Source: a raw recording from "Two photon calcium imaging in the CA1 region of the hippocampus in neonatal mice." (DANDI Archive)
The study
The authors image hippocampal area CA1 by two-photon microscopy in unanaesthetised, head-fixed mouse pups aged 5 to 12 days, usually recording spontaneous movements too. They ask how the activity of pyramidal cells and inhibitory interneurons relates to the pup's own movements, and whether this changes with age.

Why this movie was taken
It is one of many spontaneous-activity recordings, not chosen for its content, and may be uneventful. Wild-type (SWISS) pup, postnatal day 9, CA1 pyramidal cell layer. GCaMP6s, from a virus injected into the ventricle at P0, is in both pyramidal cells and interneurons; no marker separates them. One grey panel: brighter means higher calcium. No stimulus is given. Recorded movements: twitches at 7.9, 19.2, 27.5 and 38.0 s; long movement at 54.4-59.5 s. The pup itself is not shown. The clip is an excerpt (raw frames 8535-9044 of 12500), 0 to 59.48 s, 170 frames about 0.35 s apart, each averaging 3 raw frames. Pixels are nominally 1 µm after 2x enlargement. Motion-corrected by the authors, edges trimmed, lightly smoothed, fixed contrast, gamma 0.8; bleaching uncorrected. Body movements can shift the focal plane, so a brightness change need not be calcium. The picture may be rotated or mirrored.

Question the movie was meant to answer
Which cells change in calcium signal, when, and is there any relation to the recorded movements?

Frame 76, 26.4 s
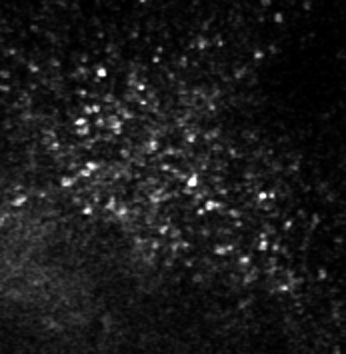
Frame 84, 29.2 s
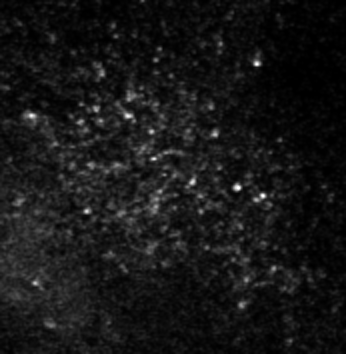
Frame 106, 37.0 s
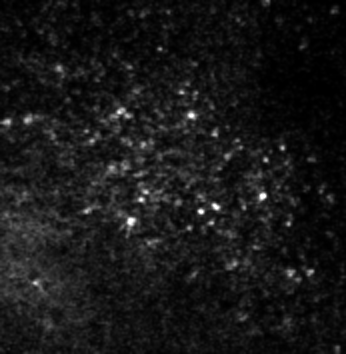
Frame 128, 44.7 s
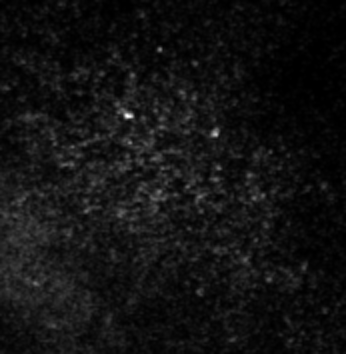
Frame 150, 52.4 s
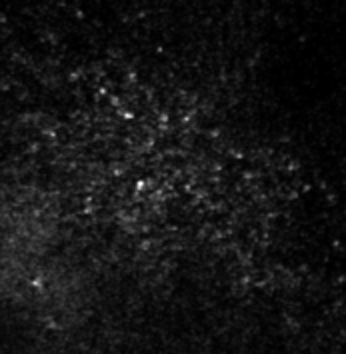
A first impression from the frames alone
A few cells brighten in the lulls and dim when the network bursts. Seen: the soma near the signal-poor corner strengthens from 30.3 to 33.8-35.5 s while the layer is nearly silent, then is weaker at 37.0 s as the burst ignites, and stands out again as the burst runs down (40.5-44 s). The landmark soma grows from 44.0 to 47.5-49.3 s in the longest lull and is dimmer at 50.7 s in the burst. Most cells do the opposite. Inference: these could be cells suppressed during bursts, cells whose tonic firing holds the network quiet until they pause, or cells whose slow calcium decay happens to overlap burst onset.

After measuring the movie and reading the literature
One cell dims when its neighbours burst
In one minute of recording from a nine-day-old mouse pup's hippocampus, one cell of 238 faded in five of seven bursts of its neighbours, which could still be coincidence, while a second cell named by the first reader did not behave this way.

The deciding tests come first. Whether one cell of 238 would oppose the bursts this strongly by chance was tested across the whole field, and the answer was not significant: the lowest cell matched it in 7.7% of joint time shifts and in 70% of a harsher randomisation. The tests that could settle it, the full recording and a marker for interneurons, could not be run.

What is seen is nevertheless clear. Spontaneous bursts cross this P9 CA1 field repeatedly, and most cells brighten with them. The soma at the edge of the signal-poor corner (cell A) climbs in the 29-36 s lull, loses more than half its brightness within 2 s as the next burst ignites, then recovers. It dims in five of seven events, stays level in one and brightens in one. Its correlation with the rest of the field is -0.57, the lowest of 238. In frames 1-83, which the reader did not cite, it is again lowest (-0.37, p = 0.015); in the reader's own window the effect alone is not significant (p = 0.16). For this cell alone, chance tests give p = 0.008, 0.025 and 0.015.

The image processing is an unlikely source. Its surround brightens while it darkens, in-plane shift is negligible, stable structures hold and clipping is trivial. Averaging three frames only blurs timing. The one-minute excerpt is the real weakness, because seven events can align by luck. A focal shift local to this cell is untested.

The landmark soma (cell B) does not fit. It brightens in the largest burst, and its late 'growth' returns to an earlier level, though it does dim in three of seven events. It rises after all four twitches, resembling the source paper's movement-activated interneurons, a post hoc result.

Cell A's fall is about as fast as the indicator can decay, so firing could have stopped or slowed near burst onset. I put genuine burst-linked suppression at about 45% and coincidence at about 40%. Inhibition, interneuron identity and any role in holding the network quiet are untested, and the order of events is not resolved at 0.35 s.

Five other movies gave no convincing second example, so 'a few cells' is not supported. I found no such cell in the source text; its rasters could not be viewed. The nearest opened paper notes adult interneuron classes inhibited during ripples. What would be new is one uncertain example at P9.

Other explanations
1. Independent slow firing, anti-phased by chance (about 40%). For: few events, slow trace, field-wide tests not significant; A gives r = -0.39 and -0.42 with the populations of two unrelated movies. Against: single-cell tests p = 0.008, 0.025 and 0.015; frames 1-83 and the plateau-excluded trace agree; 0 of 714 cell-by-other-movie pairings reached -0.57.
2. Slow decay overlapping burst onset, as a full account (about 5%, beyond rival 1). For: the 36 s fall is no faster than indicator decay. Against: activity inferred with decay times of 1.2, 1.8 and 2.5 s still correlates -0.58 to -0.56, strongest at zero lag, and the plateau held about 4 s.
3. Focus shift, neuropil or detector artefact (about 10%). Against: artefact checks. For: an axial shift local to A is untested; its centroid moved 1.0 px (38 s) to 2.4 px (3.5-12.7 s, very dim soma), and few flat structures lie close by.
4. Pacemaker or gate: A's pause releases the burst (a sub-case of the preferred reading, under 5%). For: at 50 s and 36 s A's decline starts within a frame or two of, or slightly before, the rise in active-cell count. Against: at 19 s A first rises with the count; best lag is 0; at 36 s the field mean is already rising when A starts down. Not resolvable at 0.35 s; cause untested.
5. Movement suppression. Against: dips at 4 s and 50 s have no twitch at onset, dips at 19, 27 and 38 s start before the twitch, and changes after twitches are inconsistent (-2, +35, +68, -32; p = 0.36 for a rise).
Cell B: twitch-related activation fits better than burst suppression (4 of 4 twitches, post hoc).

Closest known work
PMC11501041 (opened), adult CA1 all-optical: nearest opened. Interneurons join synchronous events in similar proportion to pyramidal cells, but it cites ivy, axo-axonic and VIP cells as inhibited during ripples. Same: burst-suppressed interneuron classes exist. Differs: adult, ripples, identified classes.
PMC11554531 (opened), review citing Dudok et al. 2021: adult CCK basket cells silent in locomotion-related theta, active at rest, suppressing PV and pyramidal cells. Same: activity opposed to pyramidal cells. Differs: adult, behavioural state. Dudok 2021 itself (PMC7979482) could not be opened.
PMC9762703 (opened), neonatal CA1 in vivo P4-P18: population coupling per cell; no negatively coupled cell in the passages read.
PMC7486410 (opened): early-born GABA hub cells act on neonatal bursts in slices, and 8 of 9 are recruited by synchronous events in adults; opposite sign to cell A.
PMC9363116 (source, opened).
Left as new: only a single, statistically uncertain P9 example, in a cell of unknown type.

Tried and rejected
Landmark soma as a second suppressed cell: rejected. A group of suppressed cells: not supported, 1 of 238 and no clear one in five other movies. Field-wide significance for cell A: failed. Cell A in the same pup's other recording: field did not register. Neuropil over-subtraction: rejected, raw traces show the dips. Clipping: negligible. Cell A leading the bursts: not resolvable, best lag zero. Cell A suppressed by twitches: not supported. Could not be run: full 12,500-frame recording, cell-type marker, local axial-focus control. Searches for burst-suppressed neonatal hippocampal neurons returned no direct report.

